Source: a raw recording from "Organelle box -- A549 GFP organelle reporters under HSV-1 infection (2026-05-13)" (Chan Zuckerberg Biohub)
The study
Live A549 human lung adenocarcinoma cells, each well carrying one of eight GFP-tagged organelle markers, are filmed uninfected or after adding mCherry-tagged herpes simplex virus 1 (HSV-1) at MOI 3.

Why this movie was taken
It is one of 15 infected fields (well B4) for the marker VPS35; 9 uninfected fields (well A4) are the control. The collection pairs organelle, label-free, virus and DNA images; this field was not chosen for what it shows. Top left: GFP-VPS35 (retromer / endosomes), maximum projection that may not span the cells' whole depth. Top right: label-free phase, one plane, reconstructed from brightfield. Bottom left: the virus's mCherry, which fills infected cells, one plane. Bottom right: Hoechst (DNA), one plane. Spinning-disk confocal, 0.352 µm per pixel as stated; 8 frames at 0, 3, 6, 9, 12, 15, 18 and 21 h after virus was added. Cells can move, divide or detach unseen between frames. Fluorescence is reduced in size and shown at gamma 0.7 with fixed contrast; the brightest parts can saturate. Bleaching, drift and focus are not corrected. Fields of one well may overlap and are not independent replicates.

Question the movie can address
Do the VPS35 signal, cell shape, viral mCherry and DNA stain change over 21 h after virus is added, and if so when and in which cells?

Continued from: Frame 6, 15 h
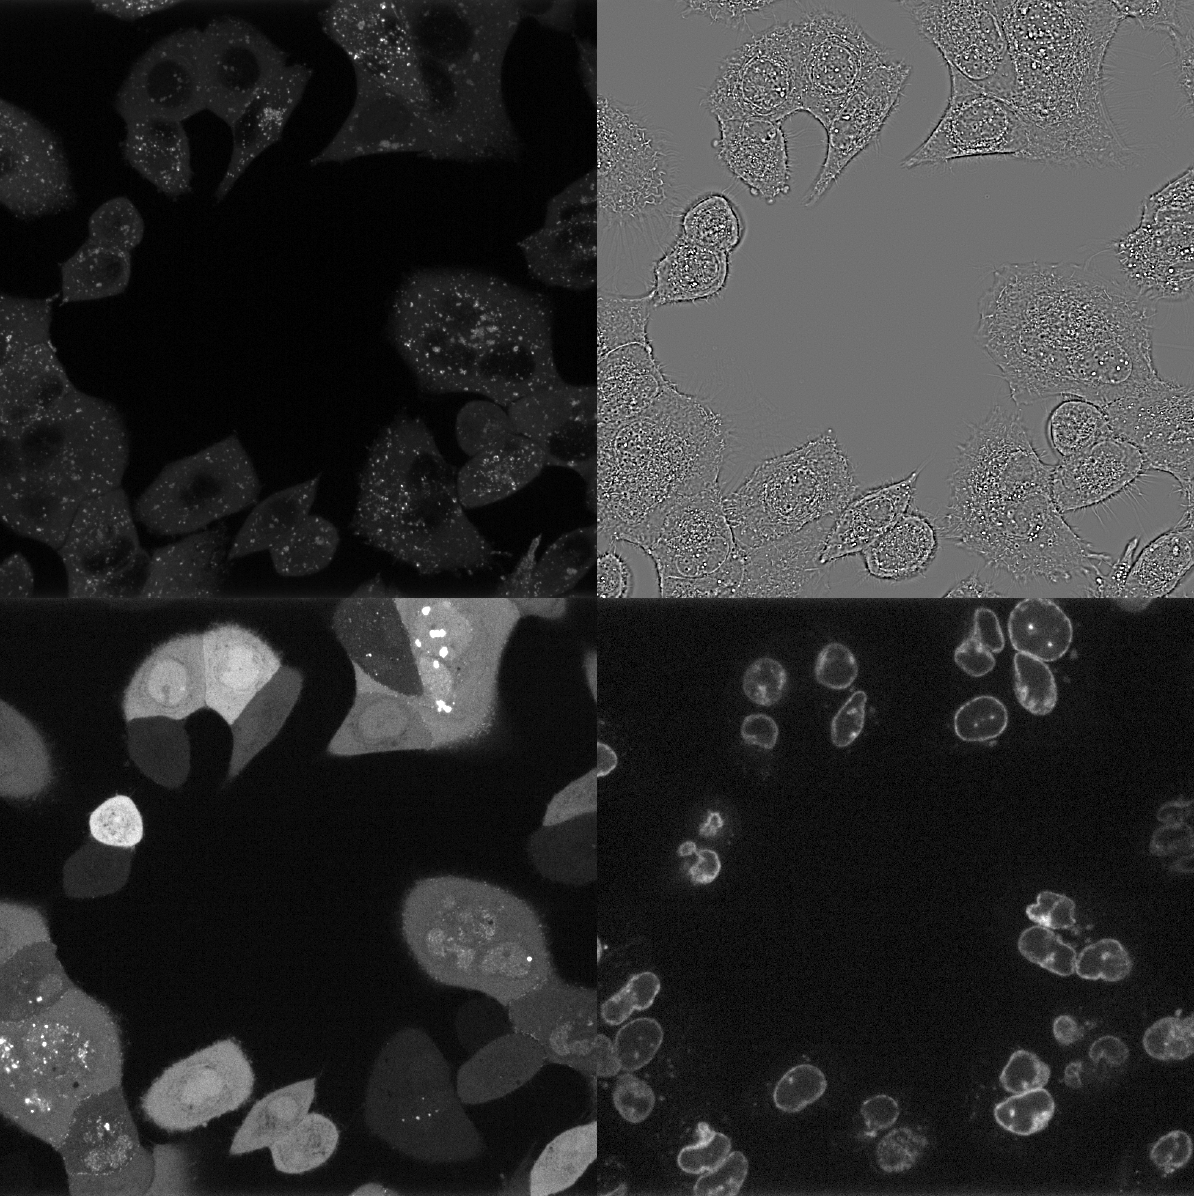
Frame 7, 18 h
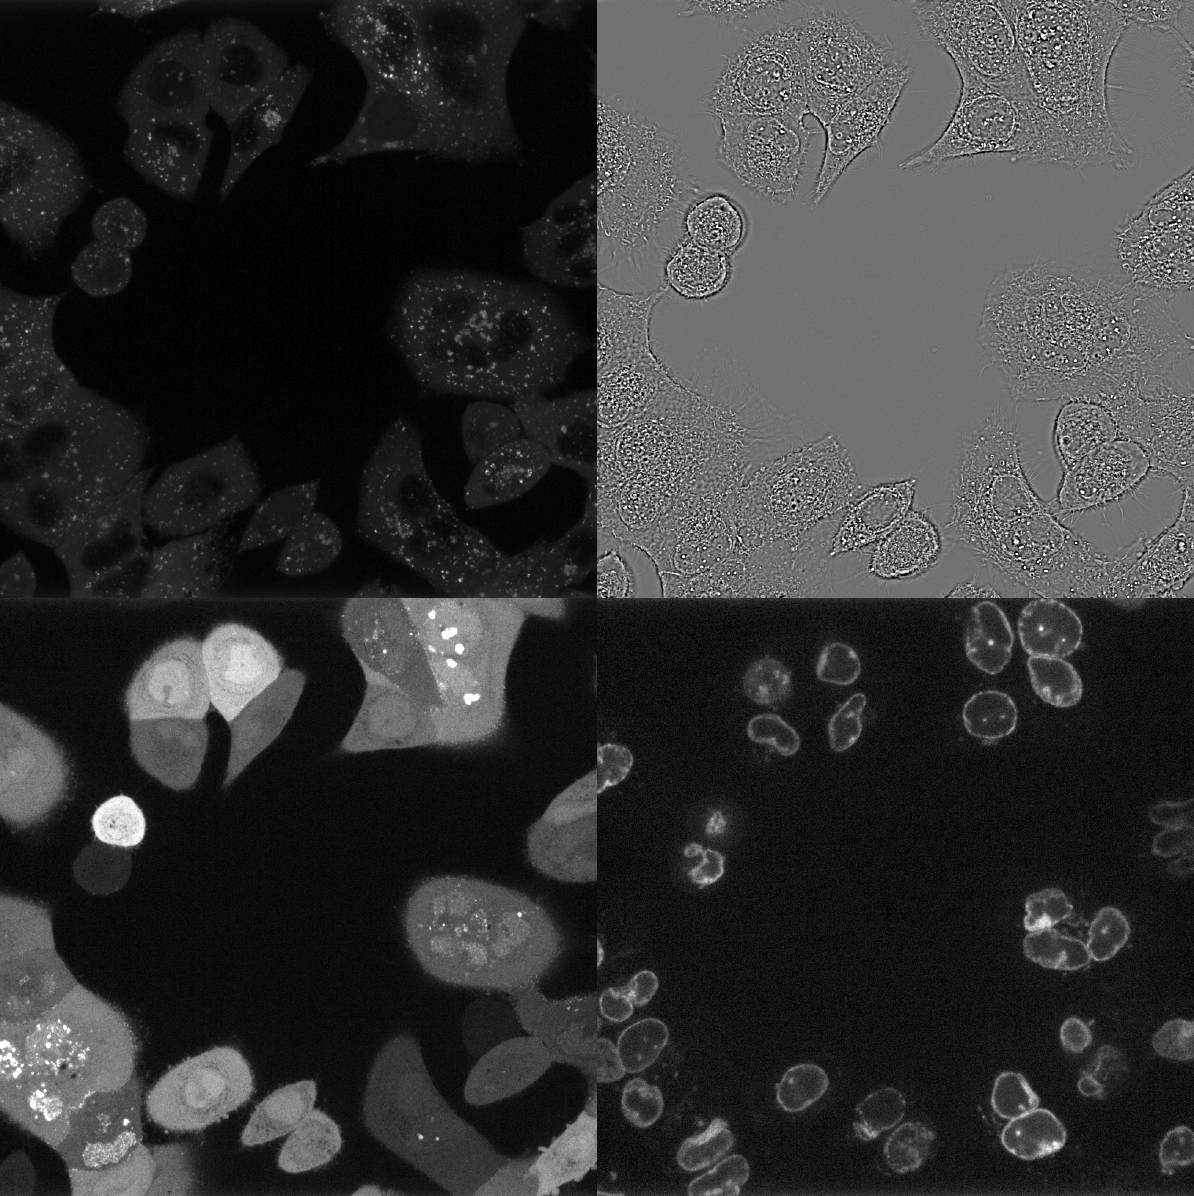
Infection is maturing in the late-expressing cells, and endosomes regroup as their nuclei change. In the cell beneath the top-left pair, mCherry has roughly tripled, the rimmed nucleus has become bean-shaped, and VPS35 puncta have gathered beside it, repeating the slender cell's sequence. Microtubule-based transport could do this, but the new indentation may simply make room. The oval cell shows somewhat more puncta than at 15 h, yet density across the field is still falling, so one cell's change does not argue against a broader loss of retromer-bearing puncta.

The intense foci in the large lower-left cell have become denser, with about 85% of their area now over its Hoechst-stained nuclei; nuclear or perinuclear assemblies fit best, while a small cluster stays beside a nucleus. mCherry puncta line its contact with the cell below, perhaps viral protein or particles at the junction. The left-edge cell now has a fringe of mCherry points or spikes like the oval cell's, perhaps surface virions or mCherry-filled protrusions.

The probably fused pair at lower right still shares even mCherry but has narrowed, with puncta gathered near its nuclei. The dim left-patch cell has rounded fully again; its chromatin, lobed since 12 h, suggests injury, not proven death.

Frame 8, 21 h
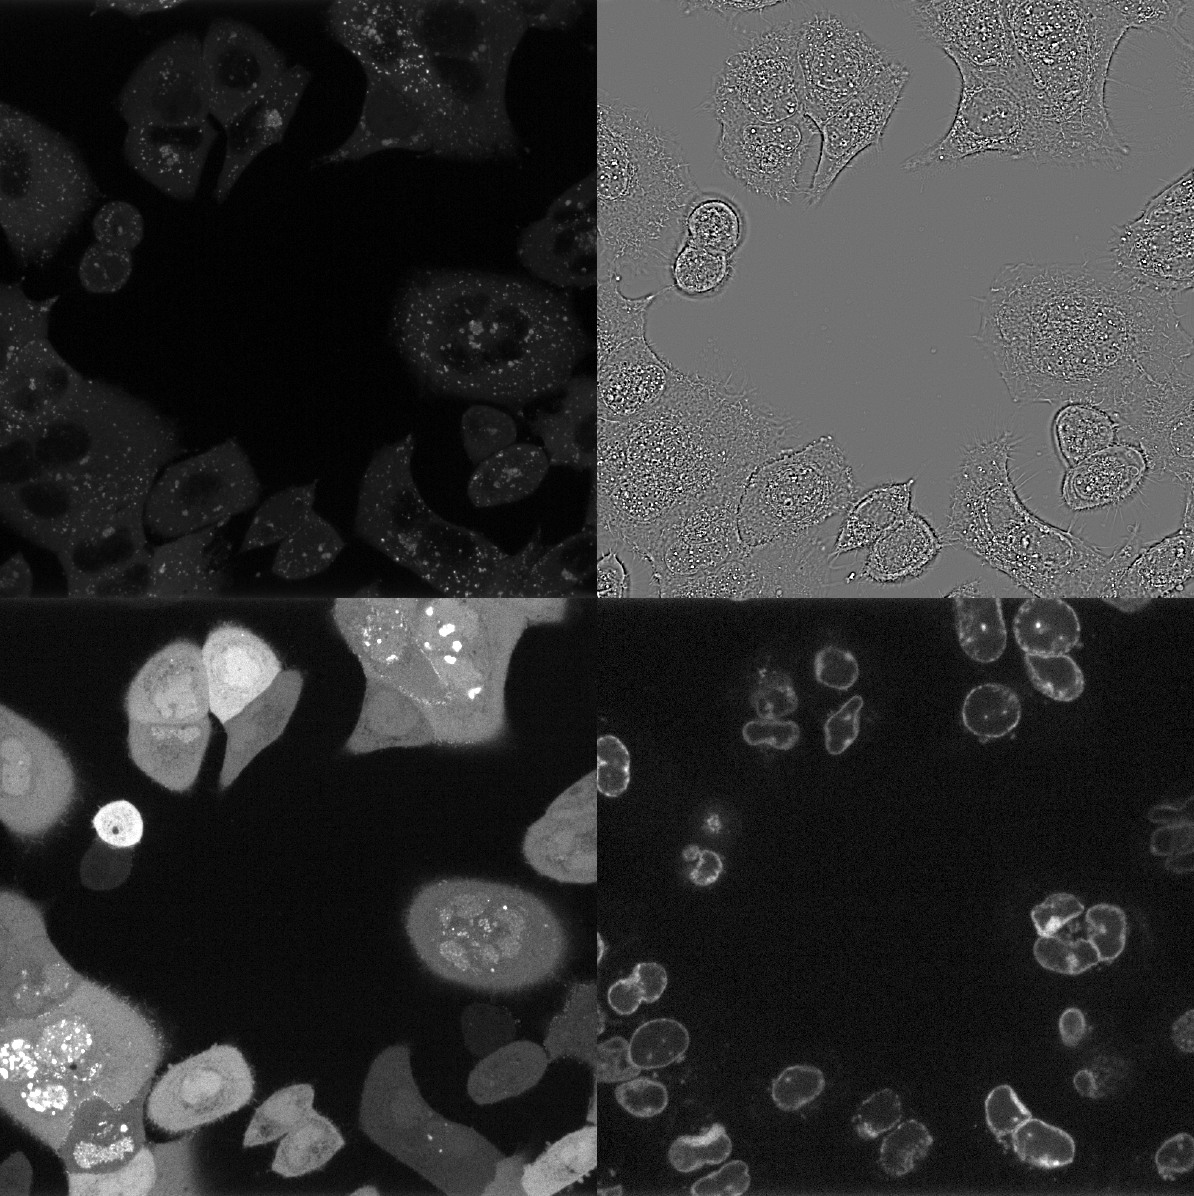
Late expressers are catching up with their neighbours, so several mCherry steps are fading. The cell beneath the top-left pair has nearly doubled its mCherry, while its brighter left neighbour has hardly changed; a step and a thin dark border remain. The slender cell beside them has been rising steadily too, without any sign of fusion. At the top edge the punctate cell has also brightened while the large cell kept its level, leaving a smaller step, and its VPS35 puncta stay on its own side. Mixing through fusion pores should dim the brighter partner, so independent viral expression explains these contacts at least as well. Similar evening at the left and right margins cannot be separated from fusion.

mCherry puncta now line the top-edge boundary densely, perhaps virions or viral protein directed to the junction, a route HSV-1 uses for cell-to-cell spread in other work. The left cell of the top-left pair has lost its clear chromatin rim and its nuclear mCherry has a ragged outline, which could mark nuclear damage or tilt out of focus.

The multinucleate cell has VPS35 clumps and mCherry foci among its crowded nuclei, compatible with endosomes gathering at a juxtanuclear assembly region; shared structures are unproven. Retromer remains on membranes, but puncta are about 45% sparser than at 0 h. The large lower-left cell stays spread despite dense nuclear foci, so advanced infection does not uniformly cause rounding.

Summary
Retromer, marked by VPS35, sorts proteins on endosomes, while HSV-1 takes over the nucleus and later uses the cell's membranes. At 0 h the cells were flat, with punctate VPS35, textured chromatin and no mCherry. By 3 h several had contracted and one was barely mCherry-positive. Nine or ten cells expressed at 6 h, about fifteen at 9 h, about twenty at 12 h and essentially all by 15 h. Chromatin moved to the nuclear rim from 6 h and in many nuclei by 12–15 h, probably displaced by viral replication compartments. From 9 h mCherry concentrated in some nuclei; in a few cells it formed intense foci, mostly over nuclei and dense by 18–21 h. Neighbours probably fused at three places by 9 h and at a fourth by 15 h. VPS35 puncta thinned by about 45% over 21 h, and those remaining gathered beside nuclei in the slender top-left cell (15 h), the cell beneath the top-left pair (18 h) and the multinucleate cell (15–21 h). Many contracted cells respread.

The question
Largely answered for timing. mCherry rises unevenly from 3–6 h, and Hoechst moves to nuclear rims from 6 h. Two uninfected fields examined show no mCherry, almost no rimmed nuclei, and cells that stay flat, divide and cover more substrate, whereas cover here falls from about 64% to 48% by 12 h. Rounding of single cells is reversible and not uniform. VPS35 puncta per cell area fall from 6 h in this field and another infected field, but change by less than 10% overall in the uninfected ones. Lower brightness does not explain the difference, although thicker cells or limited imaging depth could contribute; retromer release, endosome loss and clustering remain possible. Diffuse VPS35 and Hoechst also dim without infection, so part of that is bleaching or dye loss. One infected and one uninfected well were compared, so well effects are not excluded.

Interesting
1. mCherry takes two forms. The oval cell expresses strongly from 6 h but keeps a mostly diffuse nuclear signal, whereas the large lower-left cell packs its nuclei with foci by 21 h. Foci are prominent in multinucleate cells but also occur in the unfused punctate cell. This could reflect infection stage, stalled assembly or aggregation. The difference is clear, its meaning uncertain. Capsid and DNA-replication-protein staining, with electron microscopy of the same cells, would test it.

2. VPS35 puncta thin out, then the remainder clusters beside nuclei. Infection-linked change has moderate confidence, retromer release low confidence. In other work extra VPS35 lowered HSV-1 yield (PMC8066283), so the pathway may matter to the virus. Endosome co-markers such as EEA1 and SNX1, with full-depth imaging and a replication inhibitor, would separate retromer release from endosome loss.

3. Fusion seems to come early: separate cells became single bodies with two or three nuclei by 9 h, two of them around the first detectable mCherry. Confidence is moderate. The mCherry steps that fade at 21 h are weaker evidence, because the two brighter partners measured did not dim. Mixing cells with different cytosolic dyes, photobleaching one partner, or using glycoprotein B-deficient virus grown on complementing cells would test it.

